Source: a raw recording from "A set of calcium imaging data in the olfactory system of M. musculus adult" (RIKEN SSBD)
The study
Two-photon GCaMP imaging in living adult mice, of olfactory sensory neurons or of mitral/tufted cell dendrites in olfactory bulb glomeruli, under controlled nasal airflow and odor presentation. Airflow rate, odor, dilution and periodic versus continuous airflow vary between series.

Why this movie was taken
It is one trial of many, not chosen for its content, and may be uneventful. It shows olfactory bulb glomeruli (mitral/tufted dendrites, inferred; GCaMP variant not recorded). Odor: amyl acetate 1:2000, inferred from the file label; artificial sniffing, one cycle per 0.6 s (inferred). Stimulus times are not recorded; onset near 43 s is inferred from other sampled trials of the series. Both panels show the same 485 x 24 µm strip (0.66 µm per pixel, enlarged 3x). Top: fluorescence, fixed contrast. Bottom: dF/F against the 36-41 s mean, blurred 4 µm: black no change, red +30%, yellow +80%, white +150% or more (clipped), blue -25%, cyan -50%. Frames are 0.105 s apart, each the mean of 3 scans, covering 36.0-63.9 s of a 70 s recording. No motion or bleaching correction, so drift or bleaching can alter dF/F.

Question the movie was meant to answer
Does fluorescence in this strip change during the trial, and if so when, where, and with any relation to the sniff cycle?

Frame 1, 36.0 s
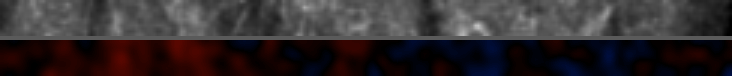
The strip crosses the glomerular layer of the olfactory bulb, where axons of sensory neurons expressing the same odorant receptor converge and release glutamate onto the apical tufts of mitral and tufted cells. GCaMP, inferred to be in those tufts, brightens as calcium enters through glutamate receptors and voltage-gated channels, so it reports a smoothed, delayed version of input and firing. The bright, finely textured patches are probably glomerular neuropil packed with dendrites; the darker gaps between them could be periglomerular borders or vessels.

In other work, each inhalation brings odor to the nose and drives a burst of receptor input, while periglomerular and short axon cells restrain the tufts, so glomeruli can be excited, suppressed or left unchanged. Airflow alone can also drive some of them, because many sensory neurons respond to mechanical pressure. The trial asks which glomeruli amyl acetate recruits, and whether they follow the 0.6 s sniff cycle.

The tissue is now at rest, before the inferred odor onset. Tufts toward one end sit slightly above their own baseline mean and several patches toward the other slightly below. Such weak, broad differences could be ongoing or airflow-driven activity, but noise, slight movement or bleaching would look the same, and one frame cannot show sniff locking.

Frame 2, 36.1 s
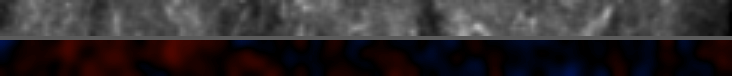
The tufts show no odor-like response over this tenth of a second, about one sixth of a sniff cycle. The main change is in the weakly raised end: one patch about 70 µm wide, bounded by darker gaps, fades as a whole from roughly 7% to 4% above its mean, while the outermost patch beside it holds near 3%. Tufts in one glomerulus share receptor input and tend to rise and fall together, so this fade could be calcium clearing after a small burst of spontaneous or airflow-driven input. Elsewhere the spots above and below baseline rearrange without a common direction, as photon noise would.

Bleaching is too slow for such a change. Two frames cannot exclude a small focus shift or show whether the fade belongs to a sniff rhythm.

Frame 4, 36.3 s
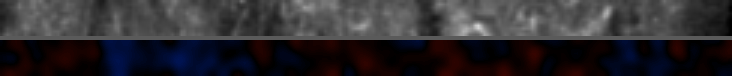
The tufts of the 70 µm patch keep losing calcium together, passing from weakly raised to about 4% below their mean by 36.3 s, a fall of some 11 points in 0.3 s. This patch lies just inside the outermost patch of the raised end, which will be called the far end. Its width is close to the median effective diameter of a mouse glomerulus, about 78 µm (PMC12686850). The outermost neuropil across the narrow gap stays slightly raised, and the large patch with the brightest processes, across the strip, rises briefly to about 3% at 36.2 s. Such patch-by-patch changes would be expected of glomeruli with separate receptor input, so the fall could be the waning phase of airflow-driven activity; GCaMP6f in mitral and tufted cells does follow sniff-linked changes (PMC7378796).

A shift in focus is not excluded. The interval covers half a sniff cycle, so repetition every 0.6 s is still untested.

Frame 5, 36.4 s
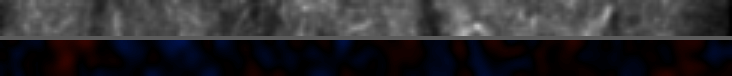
The tufts of the 70 µm far-end patch are regaining calcium, moving from about 4% to 2% below their mean within 0.1 s. All parts of the patch rise; the inner side stays about one point lower, a difference too small to separate from noise. The patch therefore still behaves as one glomerular unit, turning from loss to gain as a new pulse of input would make it do. Over the same step the bright-process patch across the strip falls back to its mean, so the two patches move in opposite directions.

Opposite movement could mean two glomeruli driven at different phases of the airflow, or a slight tilt of the tissue. No glomerulus responds strongly and less than one sniff cycle has passed, so rhythm remains untested.

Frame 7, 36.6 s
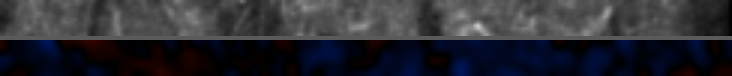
The tufts in the 70 µm far-end patch now rise weakly above their mean, by about 1%, completing a fall and recovery. The bright-process patch across the strip, beyond the middle dark gap, sinks to about 3% below its mean, and the middle neuropil slips about 2%. The outermost far-end patch also dips slightly, so it does not follow its neighbour.

This partly restores the imbalance seen at 36.0 s, one 0.6 s sniff cycle ago, as expected if airflow rhythmically drives some glomeruli and others lag or are inhibited. One partial repeat is only a hint. The dip spans several patches, so a slight tilt or focus shift, perhaps from breathing, is also possible. No glomerulus responds strongly.

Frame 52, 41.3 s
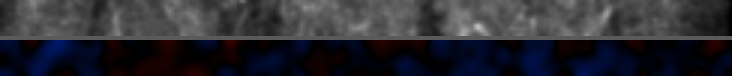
The tufts are still in their pre-odor state, but they are not silent. Through the 4.7 s since the last note, the 70 µm far-end patch gains and loses calcium as one unit every 0.60 s, swinging about 5% either side of its mean. Its latest cycle is high at 40.7-40.8 s, about 8% low at 41.1 s and recovering by 41.3 s. The bright-process patch keeps the same period at half the size and peaks about 0.28 s later, close to half a cycle. The middle neuropil follows more weakly, and the outermost patch shows at most a trace.

Airflow alone therefore probably drives these glomeruli on every inferred sniff. In other work, odor-free airflow activates receptor axons in about half of glomeruli and mitral dendrites in about 80% (PMC13116878), through pressure-sensitive receptor neurons. One phase within a patch, different phases between patches and borders at the gaps fit separate inputs. The tissue makes no sideways movement at this period larger than about 0.1 µm, so lateral movement is an unlikely cause; a small focus change is harder to exclude. No lasting rise, bleaching or odor response has appeared.

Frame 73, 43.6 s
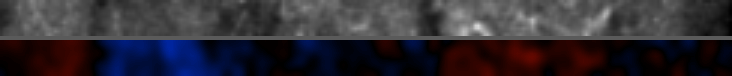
The two far-end glomeruli are drifting apart. The 70 µm inner patch keeps its 0.6 s rhythm, but the whole cycle has slid downward: its troughs at 42.9 and 43.6 s reach about -9%, and the crest between them, at 43.1-43.2 s, only -3%, whereas its earlier crests rose about 5% above the mean. The outermost patch, across the narrow gap, rises slowly from near its mean to about 5% between 42.6 and 43.5 s, with little sign of the rhythm. Opposite changes meeting at a gap suggest separate inputs, one slightly excited and the other losing ongoing activity. The slide began around 41.5-42 s, before the inferred 43 s odor onset, so spontaneous change or slow focus drift is at least as likely as inhibition by odor-driven neighbours.

The bright-process patch, toward the other end, continues its own rhythm nearly half a cycle out of step: high at 42.9 s, low at 43.1-43.2 s and about 5% high by 43.6 s, slightly above its earlier crests.

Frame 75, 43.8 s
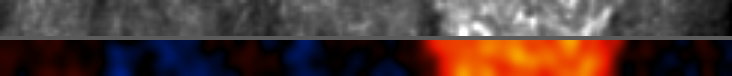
The tufts in the bright-process patch now respond strongly, almost certainly to amyl acetate reaching their receptor neurons. From about 5% above its mean at 43.6 s, the patch climbs to roughly 24% by 43.7 s and 46% by 43.8 s. Nearly all of it brightens together and stops sharply at its borders, as expected when receptor axons release glutamate onto tufts sharing one glomerulus, and calcium enters through glutamate receptors and voltage-gated channels. The processes brighten without visibly shifting, so movement cannot explain this rise.

The responding area is about 120 µm wide, larger than most mouse glomeruli, so it could be one large glomerulus or two similarly tuned neighbours. The rise begins where the next crest of the patch's airflow rhythm was due, which fits odor arriving with an inhalation, although one rise cannot prove it. Adjacent glomeruli stay near baseline. The inner far-end patch climbs from -9% to -5%, the expected upswing of its own sniff cycle, so no inhibition linked to the excitation shows yet.

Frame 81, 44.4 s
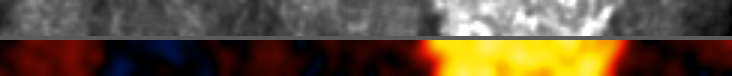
The strongly responding tufts gain calcium in two steps, probably because successive inhalations bring fresh amyl acetate. After the first rise they reach roughly 67% above their mean by 44.0 s and hold at 65-70% through 44.2 s, then climb to about 85% at 44.3-44.4 s, one 0.6 s cycle after the first jump. GCaMP barely falls between the two, as expected when its calcium signal clears more slowly than input arrives, so responses add up. Two steps at the sniff period, in a patch that already followed it, support sniff-driven input.

The outermost far-end glomerulus, about 60 µm wide, is also excited, but about 0.3 s later and more briefly: it brightens from 44.0 s, peaks near 17% at 44.2 s and declines to 11% by 44.4 s. Lower-affinity receptors or slower odor delivery could delay it. Its 70 µm inner neighbour is low at 44.1-44.2 s, near -9%, then rebounds to -2% by 44.4 s. That is its usual sniff swing around a slightly depressed mean, so it gives no clear evidence of inhibition by the active glomerulus.

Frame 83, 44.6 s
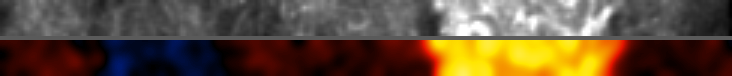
The strongly excited tufts have passed their peak and start losing calcium between inhalations, from about 85% above their mean at 44.4 s to 82% at 44.5 s and 77% by 44.6 s. Receptor input has probably eased after the second inhalation while calcium extrusion and GCaMP unbinding continue. A third rise, due near 44.9-45.0 s, would test the sniff-locking idea. Weak rises of 5-9% also appear in the dark gap crossed by thin processes, the middle neuropil and the dim neuropil beyond the responder; these could be weakly recruited dendrites or light scattered from the bright glomerulus.

The outermost far-end tufts fall further, to about 8%, so this excitation looks brief. Across the narrow gap, the 70 µm patch turns down again from its crest near 44.4-44.5 s, one cycle after the turn at 43.8 s. That repeats its resting rhythm, so no new inhibition needs to be invoked.

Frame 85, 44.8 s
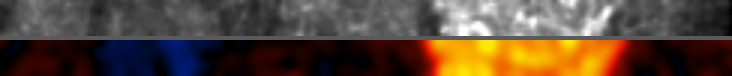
The strongly excited tufts keep losing calcium between inhalations, from 77% above their mean at 44.6 s to about 70% at 44.7 s and 64% at 44.8 s. The loss spans the whole glomerular area, although a few spots and processes stay brighter. Receptor input has probably eased, letting calcium extrusion and GCaMP unbinding show. Local inhibition or receptor adaptation could add to the fall. No third rise has begun, so the test of sniff locking still lies ahead.

The 70 µm far-end patch reaches about -7% at 44.7 s and is level at 44.8 s, 0.6 s after its low at 44.1-44.2 s, so it is at the trough of its sniff rhythm rather than newly suppressed. The outermost patch has faded to about 4%, and the weak elevation in the middle neuropil is also shrinking.

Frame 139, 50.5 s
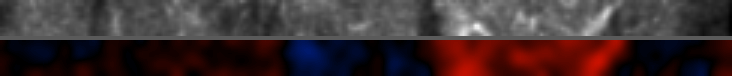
The strongly excited tufts have lost most of their odor-evoked calcium while still being driven on every sniff. The third rise arrives on time, reaching 68% at 45.0 s, and crests follow about every 0.6 s: 51% at 45.7 s, 40% at 46.3 s, then steadily lower to about 15% at 50.5 s. The oblique process remains near 19%. This repeated re-excitation suggests that odor still reaches the receptor neurons while the response adapts, quickly over about 1.5 s and then more slowly. In other work, lasting odor weakens receptor neurons themselves (PMC4585128), while repeated odor can also weaken bulb output when input is stable (PMC8474650).

The rhythm has also changed phase. The responder now peaks only about 0.1 s after the 70 µm far-end patch, whereas before odor it lagged by 0.28 s. Odor probably evokes spikes at a different point of the sniff than airflow does. The far-end patch keeps its own timing and swings by about 4%, so neither shared movement nor sustained suppression explains it.

The outermost far-end patch has a second transient, to 11% at 45.9 s. The process-crossed gap stays about 4% raised, and the middle neuropil settles 3-4% below its mean from about 49 s; lost input or focus drift could explain that.

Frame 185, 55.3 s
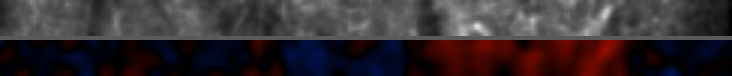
The excited tufts decline only slowly now, with sniff crests falling from about 15% to 9% above their mean; the oblique process stays higher, near 13%. That process may clear calcium more slowly or retain some input, although a slight focus change could also favour it.

The sniff rhythm persists on this weak response, by about 3% either side: the tufts sag to 4% at 55.1 s and recover to 9% by 55.3 s. The swing is as large as before odor, but its timing is not the same. The tufts peak about 0.12 s after the far-end patch rather than 0.28 s, so amyl acetate is probably still shaping each sniff response despite strong adaptation. The 70 µm far-end patch continues its rhythm unchanged in timing, at about 4%.

The middle neuropil remains about 3% below its mean although its neighbour's excitation has shrunk. That makes lateral inhibition from that glomerulus less likely; lost ongoing input, local focus drift or bleaching are at least as plausible.

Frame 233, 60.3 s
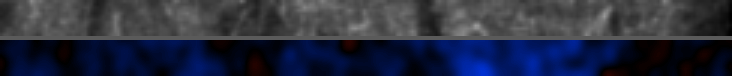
The responding glomerulus abruptly loses its drive. From 9% above their mean at 55.4 s, its tufts fall to zero by 55.7 s, -7% by 56.1 s and -9 to -10% by 57.2 s, then hold near -11%. So sudden an end, about 12 s after onset and following the slow decline, probably marks the removal of odor. The fall does not stop at rest, and the sniff rhythm nearly vanishes with it: the swing shrinks from nearly 3% to about 0.6%, whereas it was 2.5% before odor. The glomerulus has therefore probably lost its airflow-driven activity as well, which would leave it below a baseline that included that activity. Receptor neurons desensitised by the odor could respond less to airflow too; lingering inhibition or reduced tuft excitability would look similar.

The 70 µm far-end patch keeps its 0.6 s rhythm at about 4%, and the dim neuropil beyond the responder keeps a weaker one, so sniffing continues and the loss is local. The deficit largely follows the borders of the odor response and appears within half a second, which argues against bleaching.

The middle neuropil is 4-6% below its mean, probably part of its slower decline. The process-crossed gap returns to baseline, as expected if its weak rise belonged to the odor response.

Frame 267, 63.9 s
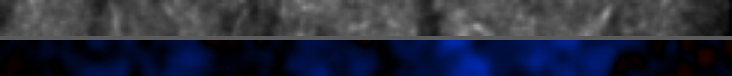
The formerly excited tufts have not regained their pre-odor level: over a further 3.6 s the glomerular area stays about 10% below its mean, at most a point shallower. Its sniff swing also remains nearly absent, under 1%, against about 2.5% before odor. Low calcium together with a lost rhythm fits airflow-driven input that has not yet returned, through receptor desensitisation, lingering inhibition or lower excitability. In other work, responses after a 30 s odor exposure took minutes to recover (PMC4585128), so little recovery here is not surprising. Focus drift could add to the deficit, but the neuropil just beyond its border is only 2-3% low, arguing against uniform bleaching. The middle neuropil is still about 4% depressed.

The 70 µm far-end patch keeps cycling: low at 63.3-63.4 s, at its mean by 63.6-63.7 s and low again by 63.9 s, still at the 0.6 s period. Its outermost neighbour rises briefly to about 4% at 63.7 s and fades, but it has shown little regular sniff locking, so the two are probably independent and common movement is a poor explanation.

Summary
In this strip, receptor axons drive mitral/tufted dendrites within glomeruli, and GCaMP reports the resulting calcium. Before odor, a far-end patch about 70 µm wide rises and falls by nearly 5% every 0.60 s. The bright-process patch does so by about 2.5%, peaking 0.28 s later. Airflow probably drives both.

From 43.6 s the bright-process patch, about 120 µm wide, is strongly excited, almost certainly by amyl acetate. It peaks near 85% above its mean at 44.4 s, then declines with time constants of about 1.4 and 8 s while still rising on each sniff. At 55.4-56.1 s it drops from +9% to -7%, probably as odor ends, and stays about 10% low to the end, almost without its sniff rhythm. The far-end patch keeps its rhythm throughout. The outermost far-end patch responds briefly, to 17% at 44.2 s and 11% at 45.9 s.

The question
Yes, fluorescence changes. The strong change is confined to one sharply bounded glomerular area, begins at 43.6-43.7 s, lasts about 12 s and is followed by a deficit. The outermost far-end transient is the only other clear odor-timed rise. Slow shifts of a few percent in the middle neuropil and the far-end patch may include focus drift or bleaching.

Fluorescence also follows a 0.60 s rhythm equal to the inferred sniff cycle. It explains most of the variation in the 70 µm far-end patch, before, during and after odor, and is present in the responder until odor ends. Patches keep different phases, with borders at the dark gaps, and the tissue does not shift sideways at this period by more than about 0.1 µm, so movement is an unlikely cause, though a focus change is not fully excluded. Sniff phase was not recorded, so the delay from inhalation is unknown.

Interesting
1. Odor changes when in the sniff cycle the responder peaks. Its lag behind the far-end patch falls from 0.28 s before odor to about 0.1 s during it, and the shift persists while the response shrinks nearly to the size of the airflow rhythm. Odor identity or strength could thus be carried by phase as well as amplitude. I am confident of the shift within this trial, less so of its cause. Recording sniff pressure and repeating trials with other odors, dilutions and clean air would test it.

2. After the drop the responder loses both its resting level and its rhythm, while the far-end patch keeps cycling. Receptor neurons desensitised to airflow, lingering inhibition or lower excitability could explain this. I am fairly confident it is neural, because it is abrupt, local and accompanied by loss of rhythm. Imaging receptor axons and tufts together during a longer recovery would separate these.

3. Excitation falls from 85% to about 9% while each sniff still evokes a rise, so odor was probably still present. Prolonged odor can weaken receptor neurons (PMC4585128), and bulb output can adapt while input stays stable (PMC8474650). This movie cannot tell which acts here; measured odor concentration and two-colour imaging of input and output would.

